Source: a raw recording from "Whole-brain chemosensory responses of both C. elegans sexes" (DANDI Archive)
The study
The authors hold adult C. elegans hermaphrodites and males in a microfluidic chip, flow food, pheromone, odour, salt, osmotic and toxic cues past the nose in random order (each 15 s, then 45 s of buffer), and compare chemosensory responses across the brain between the sexes.

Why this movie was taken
It is one recording of many in that collection, not chosen for what it shows, and may be uneventful. An adult male (NeuroPAL strain with GCaMP6s in all neuronal nuclei) lies folded in a U-shaped trap. Left panel: whole field, head on the left with nose up, tail on the right, mid-body out of view; green is GCaMP6s (brighter means more calcium), magenta a calcium-insensitive red marker of neuronal nuclei. Small specks along the body can be gut autofluorescence. Right panel: the same head enlarged 2x, GCaMP6s alone in gray. Isoamyl alcohol 1:100 is delivered from 15.4 to 30.5 s, its first presentation in this recording; buffer flows before and after. There are 160 frames, about 0.38 s apart, over 59.77 s; left-panel pixels are 0.4 µm. Each frame is a maximum projection of 23 smoothed planes, so nuclei at different depths can overlap. Contrast is fixed; motion and bleaching are uncorrected.

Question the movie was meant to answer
Does calcium in head or tail neurons change around odour delivery and, if so, where, when and in which direction?

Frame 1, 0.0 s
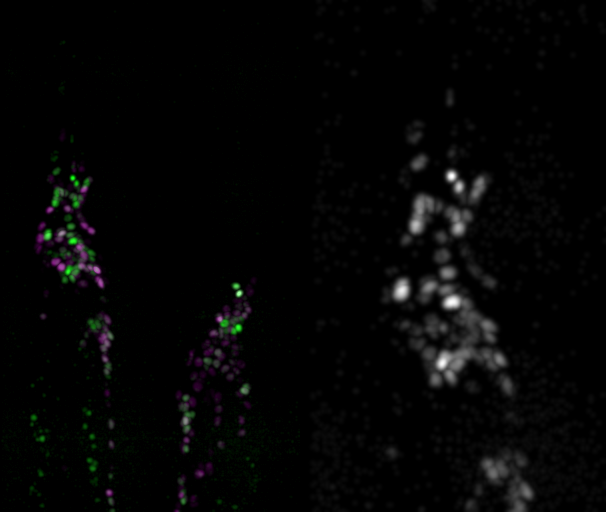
The male's nervous system is in its pre-stimulus state: buffer is flowing past the nose, and odour is due in about 15 s. GCaMP6s in each nucleus follows calcium that rises when the neuron depolarises, with nuclear signal somewhat slower than that at the synapse. Neuronal nuclei crowd into the head ganglia around the pharynx, with a further cluster and a chain of nuclei, probably retrovesicular ganglion and ventral cord, trailing behind. The tail holds another dense group, as expected in males, whose tail ganglia include many extra mating neurons. The specks along the body that lack the red neuronal marker are probably gut granules.

In other work, amphid neurons with endings at the nose detect isoamyl alcohol. AWC is inhibited by odour and rebounds on removal. At 1%, the dilution used here, the odour also excites ASH and AWA, whereas AWB calcium falls and then rises on removal (PMC8600271). Interneurons then turn these signals into movement choices. This test asks which cells respond at onset, during odour or at removal.

At present a few head nuclei and two small tail groups far outshine dimmer neighbours. One frame cannot separate high calcium from strong reporter expression, and position alone does not identify these cells, so this serves as the baseline.

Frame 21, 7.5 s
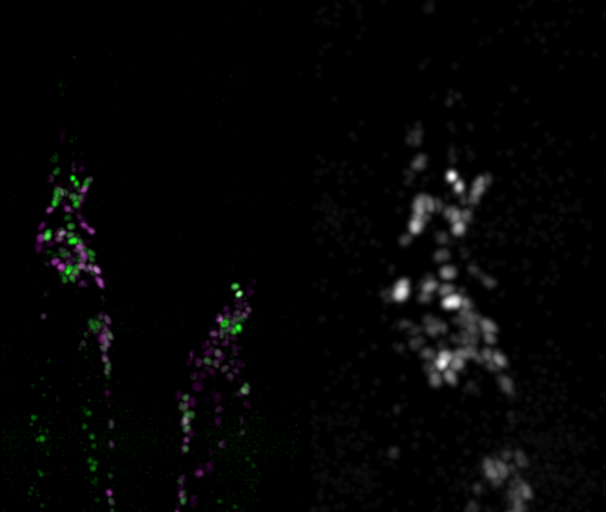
The male's head and tail ganglia hold a steady resting pattern while buffer flows past the nose. The same few head nuclei and the two tail groups remain the brightest through these 7.5 s, and no nucleus shows a clear, sustained rise or fall beyond frame-to-frame flicker. The head also stays nearly still, so brightness can be compared cell by cell.

Because nuclear GCaMP6s signals usually change over about a second to several seconds, a strong burst in a well-separated neuron should have been visible. The persistent bright nuclei therefore probably reflect high reporter expression, tonic calcium or both, rather than brief bursts caught at the first frame. Weak activity, or changes in overlapping nuclei, could still be hidden.

In other whole-brain recordings, immobilised worms can switch spontaneously between network states involving many neurons; no such switch is evident here. This quiet stretch gives a useful baseline, though it is too short to rule out later spontaneous events.

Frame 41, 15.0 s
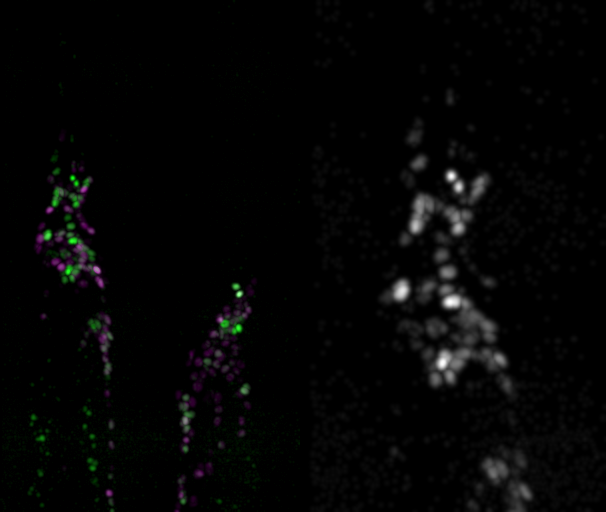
The male's head and tail ganglia stay largely at rest through the last of the buffer period, but a few head neurons are already drifting down; odour is due about 0.4 s after this frame. The bright head nuclei and both tail groups hold their levels. One modest nucleus between the bright flank nucleus and the bright mid-head neuron loses roughly 40% of its GCaMP6s signal between about 8 and 13 s and stays low. A dim nucleus on the opposite flank loses about half of its signal, and two others near the posterior cluster fade more weakly.

These losses last, so they are more than flicker. Their calcium may be falling spontaneously, though the first of them also fades in the red neuronal marker, which leaves a small change in depth possible. Nearby bright nuclei do not fade, so bleaching alone is a poor explanation.

No rise and no large network switch has appeared in about 15 s. A clear increase starting after odour arrives would therefore stand out, but any fall in these dim cells would have to be judged against a baseline that was already sinking, and one trial could not exclude coincidence.

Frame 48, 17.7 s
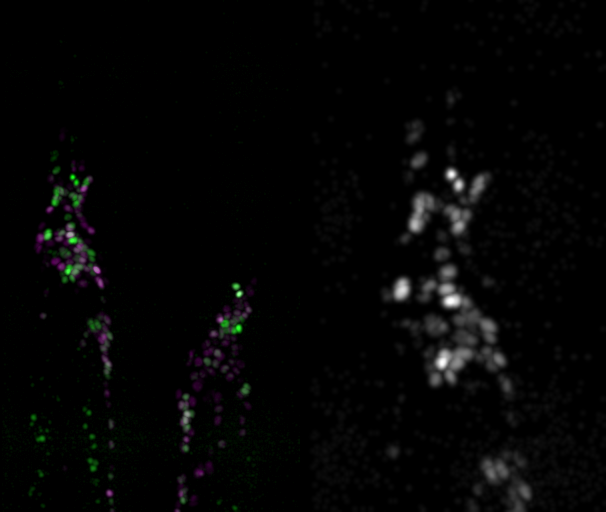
A first candidate odour response is emerging, in the head and in the tail together, about 2 s after isoamyl alcohol delivery begins. In the head, one nucleus just anterior to the bright mid-head neuron holds near baseline until about 17 s, then gains roughly three quarters in GCaMP6s signal by 17.7 s. In the tail, one nucleus in the chain leading into the tail ganglia, probably pre-anal ganglion or posterior ventral cord, rises by about 40% over the same second. Part of the posterior head cluster is only starting to brighten.

The nearby bright neurons and the two bright tail groups barely change, so a general shift in focus or illumination is unlikely. The red neuronal marker, expected to ignore calcium, brightens in the same two nuclei, so it is not a steady reference here. Near-simultaneous rises at both ends of the worm fit a signal carried by interneurons along the nerve cord better than a purely local sensory event, but position names neither cell.

Several dim head nuclei fade further. Some were sinking before odour, so inhibition is possible but not established. The head also begins to slide toward the nose by a few tenths of a micrometre, which could reflect the first muscle response or a pressure change.

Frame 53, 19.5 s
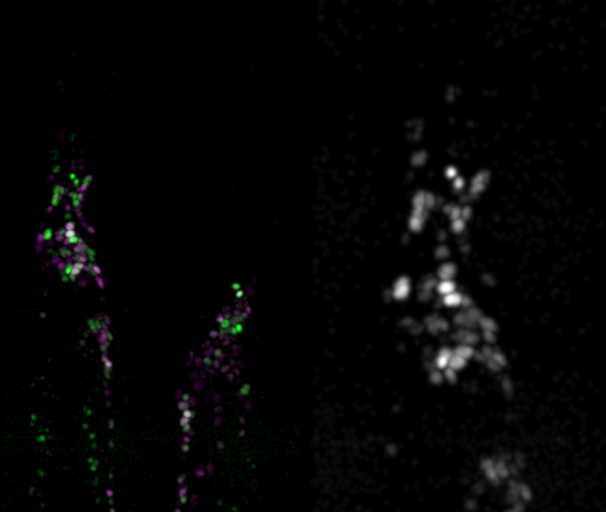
The candidate response has strengthened into a calcium rise that spans head, ventral cord and tail about 4 s into odour delivery. The nucleus just anterior to the bright mid-head neuron more than triples its pre-odour GCaMP6s signal, reaching the display ceiling at about 19.2 s, so its match with the bright neighbour is a limit of the display and its true peak is hidden. Two nuclei beside the brightest member of the posterior head cluster climb to about 1.7 times baseline. The tail-chain nucleus has nearly doubled, and a nucleus in the chain just behind the head is also rising.

A rise spread over a second or more fits continued depolarisation while odour is present, with calcium building up in the nucleus, better than a single brief burst. The first responder could be an odour-activated sensory neuron such as ASH, which 1% isoamyl alcohol excites (PMC8600271), or an interneuron driven by one. The cord and tail cells are more likely to be downstream targets, since the odour was delivered to the nose.

The most anterior pair, the bright flank nucleus and the two bright tail groups barely change, so a focus shift is an unlikely cause. Several dim head nuclei keep losing signal, making a fall in calcium in part of the network plausible.

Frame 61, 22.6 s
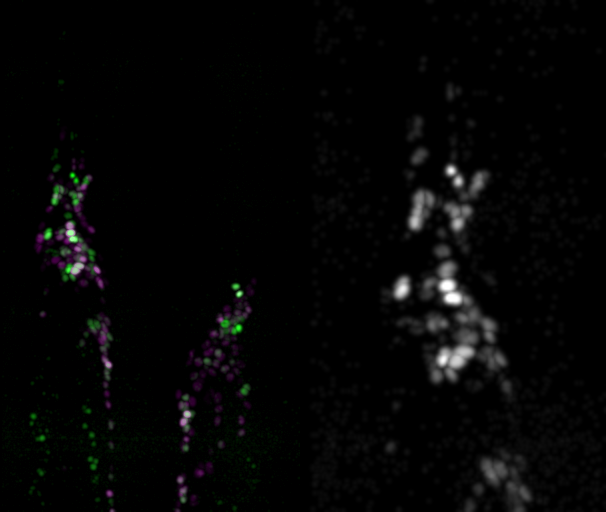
The odour-linked activity is recruiting more neurons rather than settling. The first responder stays at the display ceiling through 22.6 s, roughly 7 s into odour, so its plateau shows sustained high calcium but could hide further gain or partial adaptation. The two nuclei beside the brightest member of the posterior head cluster keep climbing and now exceed twice their pre-odour GCaMP6s signal. They are a second clear response, slower than the first. The tail-chain nucleus also passes twice its baseline, and two nuclei farther forward in the posterior cord begin to brighten, as does part of the chain behind the head.

Other head neurons move the opposite way. Dim nuclei on the flank opposite the bright one, beside the posterior cluster and at its rear edge keep losing signal. Individually they are faint, and some were sinking before odour, but a shared fall while other cells rise fits inhibition or loss of tonic drive.

Opposed groups of cells changing together resemble the shift between locomotor command states described in other whole-brain work. That reading is a guess without cell identities. The anterior pair and the two bright tail groups hold their levels.

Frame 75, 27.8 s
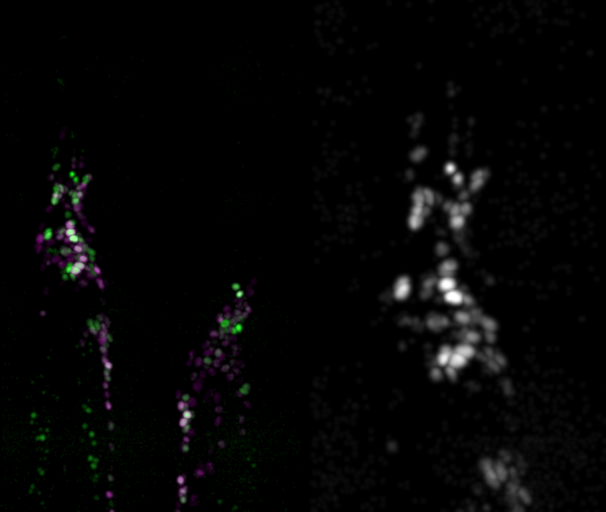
A later wave of calcium rises joins the sustained response, about 7 to 12 s into odour. The first responder remains at the display ceiling, so its high-calcium state has lasted about 9 s with odour present. Just posterior to the bright mid-head pair, a dim nucleus that had barely begun to change grows to more than twice its pre-odour GCaMP6s signal by 27.8 s, and the nucleus behind it does the same more gradually. The two responders of the posterior cluster gain a little more and level off from about 25 s at roughly 2.5 times baseline.

The wave reaches the cord and tail. The tail-chain nucleus approaches three times baseline, a nucleus beside it starts to rise at about 26 s, and another farther forward climbs to more than three times its resting level. Staggered, slow rises of this kind fit motor neurons and interneurons integrating a sustained command better than fast sensory responses.

The nucleus at the rear edge of the posterior cluster has lost about half of its signal since before odour, and dim flank nuclei remain low. The head has moved up to about 1.6 µm toward the nose, so changed overlap may distort some faint cells. It cannot explain rises in the tail, which hardly moves. Odour ends in under 3 s.

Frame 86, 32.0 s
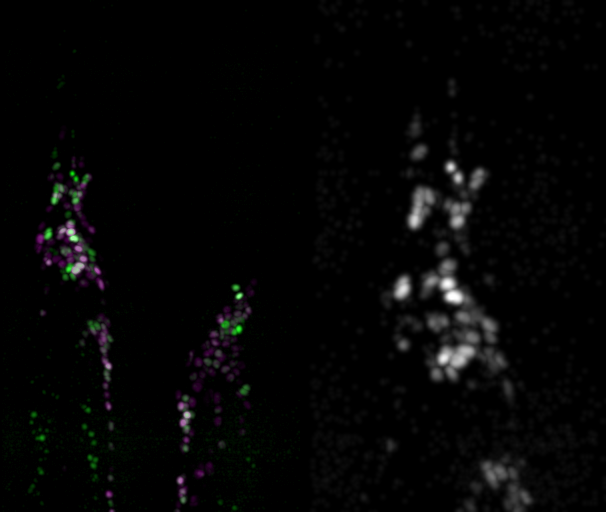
The odour has now been gone about 1.5 s, and the activated neurons are starting to release their calcium. The posterior-cluster pair falls first and most plainly, losing close to a quarter of its elevated GCaMP6s signal in one member by 32.0 s. The main tail-chain nucleus drops from nearly three times baseline to just over two, and its neighbour farther forward also declines. The first responder only now comes off the display ceiling. A near-common decline in head, cord and tail fits loss of a shared odour-driven excitation, delayed by washout and slow nuclear clearance.

Two head nuclei rise instead. One, between the responder and the bright flank nucleus, gains about 50% around removal, returning toward the level it held at the start of the recording. It is a candidate OFF response, by release from inhibition or relay from a rebounding sensory neuron. The other, on the same flank farther back, climbs about fivefold from a very dim level, but starts roughly a second or more before removal, so removal cannot have started its rise. The red neuronal marker rises in both, as it did in the odour-activated cells, so it does not single these two out as depth artefacts.

The mid-ganglia late risers still hold most of their gain. The anterior pair and the two bright tail groups change little.

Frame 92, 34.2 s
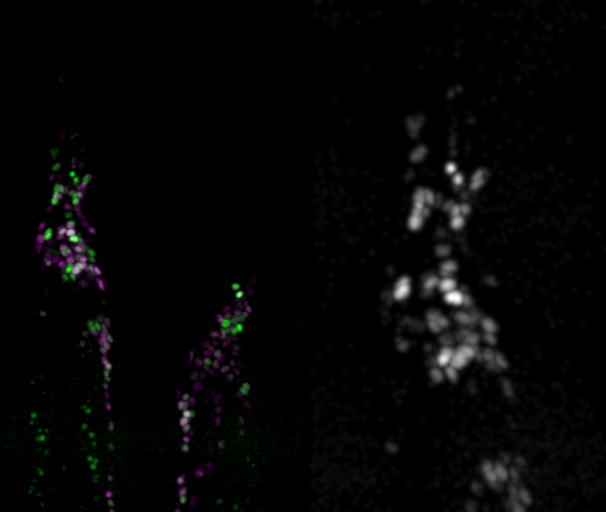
The activated network is now clearly losing calcium, which supports an odour-dependent response. From 32.0 to 34.2 s, about 1.5 to 3.7 s after the switch to buffer, the first responder dims steadily and falls below the bright neighbour it had seemed to match. The posterior-cluster pair, the two mid-ganglia late risers, the nucleus in the chain behind the head and the tail-chain nuclei all decline with it. The bright neighbour and the anterior pair hold their levels, so bleaching or a general focus shift is an unlikely cause. All these cells remain above their pre-odour levels, and the gradual fall fits calcium clearing from the nucleus and unbinding from GCaMP6s.

The candidate OFF nucleus peaks at about 33 s, roughly 70% above its level during odour, then stops growing. The nucleus farther back on the same flank declines from its peak near 32 s, so it gave a transient around removal rather than a lasting change. Nuclei in the middle of the ganglia, behind the bright pair, brighten slightly.

Some of the dim head nuclei that had fallen during odour begin to regain signal. A rise in these cells as the others fall fits the network leaving one activity state for another. The head has also started to slide back.

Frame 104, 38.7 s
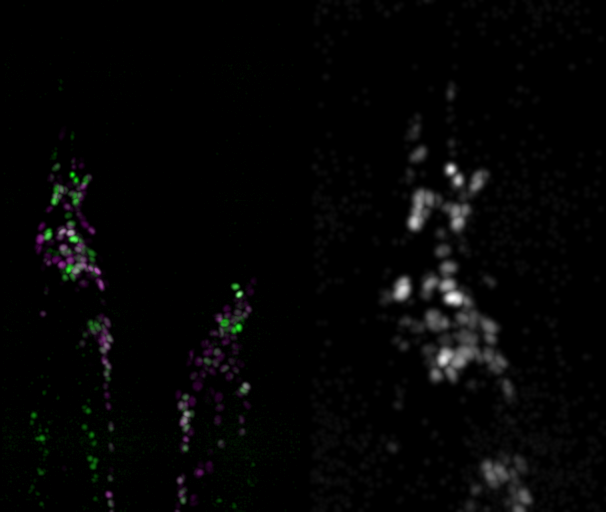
The activated neurons keep returning toward rest as calcium leaves their nuclei, now about 8 s after odour removal. The first responder's GCaMP6s signal falls to roughly half of its clipped plateau and ends well below the bright neighbour. The posterior-cluster pair, the mid-ganglia late risers and the nucleus in the chain behind the head lose most of their remaining gain, and the main tail-chain nucleus falls to about 1.4 times baseline. The neighbour, the anterior pair and the bright flank nucleus hold steady. This slowing decline, shared by distant cells, fits lost excitation followed by gradual calcium clearance.

Cells that had dimmed during odour continue to recover, including one beside the posterior cluster. In the tail, a nucleus on the side opposite the responding chain, which had also dimmed during odour, brightens past its level at odour onset. It may be rebounding from inhibition, though the tail moves slightly at this point and a small shift could add to the change.

The candidate OFF nucleus fades a little from its peak and does not grow again, which fits a single modest rebound. The two bright tail groups show no comparable response.

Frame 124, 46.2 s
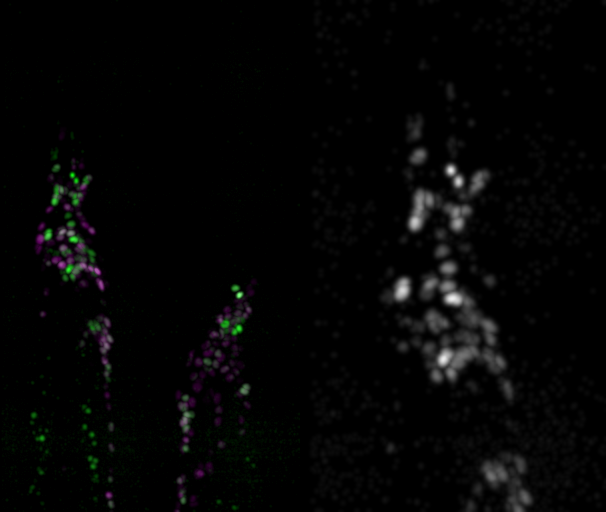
The network is settling back toward rest, about 8 to 16 s after odour removal. The first responder keeps losing nuclear calcium, but slowly: its GCaMP6s signal slips further below its bright neighbour and is now close to that of the modest nucleus just anterior to it. Most of its recovery came in the first several seconds after removal, leaving a slow tail that probably reflects residual calcium clearance, weak lingering drive or both. No second burst interrupts the decline.

The posterior-cluster pair and the nucleus in the chain behind the head are back near their pre-odour levels, and the main tail-chain nucleus is within about a tenth of its own. The mid-ganglia late risers end slightly below their starting level, so mild bleaching or a depth change may add to the fall in calcium there.

Of the cells that dimmed during odour, those on the flank opposite the bright one and beside the posterior cluster have regained much of their signal, whereas the nucleus at the rear edge of the cluster stays low. The candidate OFF nucleus keeps fading from its peak without a renewed rise. The anterior pair, bright flank nucleus and two bright tail groups hold nearly steady.

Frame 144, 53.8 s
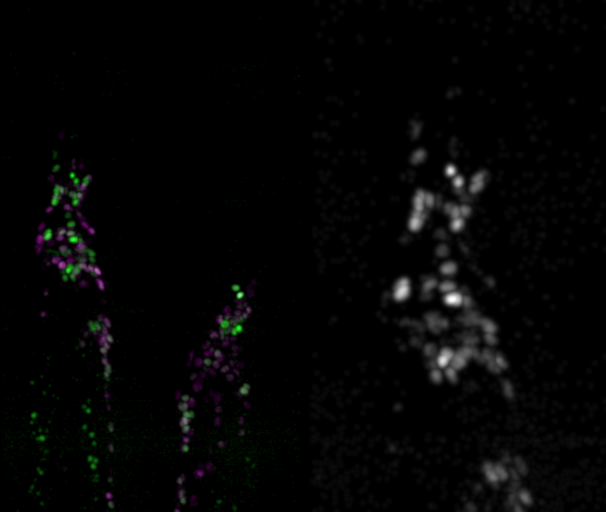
The network has largely settled into a post-odour resting state, now about 16 to 23 s after removal. The first responder loses a little more GCaMP6s signal and now sits at or just below the level of the modest nucleus anterior to it, while its bright neighbour holds. Its calcium has come close to rest, and no late rebound or second burst appears. The posterior-cluster pair and the main tail-chain nucleus are also at about their pre-odour levels, so the excitation in head and tail has proved reversible.

The candidate OFF nucleus fades further, along with several dim mid-ganglia nuclei. It is now back to about the level it held just before odour. Small losses shared by scattered cells could come from mild bleaching or a depth change as well as falling calcium. The nucleus at the rear edge of the posterior cluster, which had dimmed during odour, recovers slowly.

The anterior pair, bright flank nucleus and both bright tail groups stay steady. The response to this presentation is therefore a reversible rise in a set of head, cord and tail neurons, with falls in others, though a single trial cannot show that it repeats.

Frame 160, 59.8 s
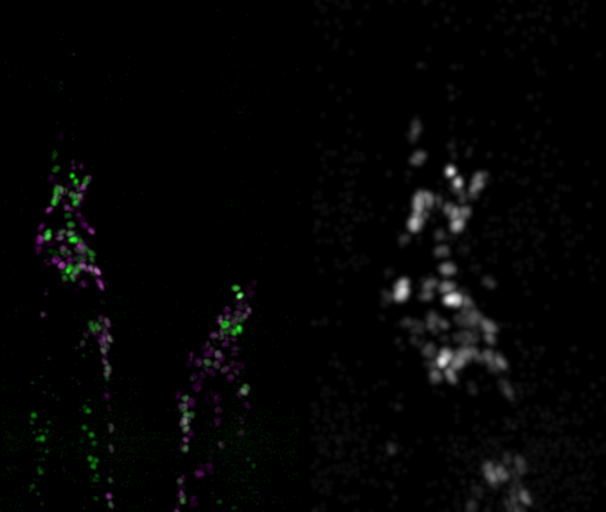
The network stays at rest through the end of the recording, about 29 s after odour removal. The first responder holds its low GCaMP6s level, at or just below the modest nucleus anterior to it, while its bright neighbour stays high. The posterior-cluster pair and the main tail-chain nucleus change no more than frame-to-frame flicker, so no late rebound appears in any clear responder. The candidate OFF nucleus drifts lower, and the anterior pair, bright flank nucleus and two bright tail groups remain steady.

Over the whole minute, the clearest answer is a distributed, reversible response. One head nucleus and one tail-chain nucleus gained calcium about 2 s into isoamyl alcohol, the posterior-cluster pair followed, and mid-ganglia, cord and further tail nuclei joined later. All declined after removal. Several dim head nuclei fell during odour and partly recovered, which suggests inhibition, although some began to fall beforehand. One head nucleus rose modestly around removal. Sustained excitation relayed through interneurons to motor neurons would fit this pattern, perhaps as an avoidance command. Naming the cells needs their NeuroPAL identities, and repeat presentations would test whether the odour reliably drives them.

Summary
Amphid sensory neurons sample chemicals at the nose and pass signals to interneurons. Nuclear GCaMP6s follows the resulting calcium with some delay. From 0 to 15 s, in buffer, most nuclei stayed near baseline, though a few dim head nuclei sank. Isoamyl alcohol began at 15.4 s. From about 17 s, a nucleus just anterior to a persistently bright mid-head neuron and a nucleus in the chain leading into the tail gained calcium together. The head cell reached the display ceiling at about 19 s and stayed there through odour, so its true peak is unknown. The tail cell approached three times baseline. Two posterior-cluster nuclei rose more slowly to about 2.5 times baseline, and mid-ganglia, ventral cord and further tail nuclei joined later. Several dim head nuclei fell. Odour ended at 30.5 s. The responders declined from about 31 s and were near rest by 46 to 54 s, while some of the fallen cells recovered. This fits sustained excitation spreading from head to cord and tail, with reduced activity in other cells.

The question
The movie answers mostly yes. Calcium rose in several head neurons and in the tail chain about 2 s or more into odour, and fell within a few seconds of removal. The 15.0, 17.7, 27.8, 38.7 and 53.8 s frames show the resting, rising, high, falling and recovered states. Some dim head nuclei probably lost calcium during odour, but a few were falling beforehand. One head nucleus rose modestly around removal, a candidate OFF response. Displacement does not explain these changes, because neighbouring nuclei kept their brightness and the tail hardly moved. The red marker is not a safe reference: it brightens and dims in the same nuclei, often more strongly than GCaMP6s, and does so in other recordings of the collection. The two signals may leak into each other or be exchanged. One trial cannot prove odour causation or identify the neurons. In a buffer-only control, a hermaphrodite, some head nuclei also changed around the flow switch.

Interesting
1. Head and tail-chain nuclei start to rise within about a second of each other, although the odour was delivered to the nose. This could be a command neuron driving motor neurons, perhaps for backward movement, with the falling cells belonging to the opposing state. Confidence is moderate for a shared network event and low for its meaning. NeuroPAL identities would show whether AVA and its motor targets are among the risers.

2. The responders are staggered: the posterior-cluster pair lags the first responder, and the mid-ganglia nucleus rises clearly only after about 22 s. They could be downstream integrators or independently driven sensory cells. Confidence in the order is fairly high, in a relay low. Silencing the identified first responder, or blocking synaptic release, would test a relay.

3. The head ganglia begin sliding toward the nose at about 17 s, with the first calcium rise, and the shift at 27.8 s ranges from about 0.4 µm on the flank to 1.6 µm in the anterior pair. They return only partly by 59.8 s. I am sure of the displacement but not its cause: muscle activity, or pressure from the flow switch. Comparing buffer-to-buffer switches and paralysed males would separate these.

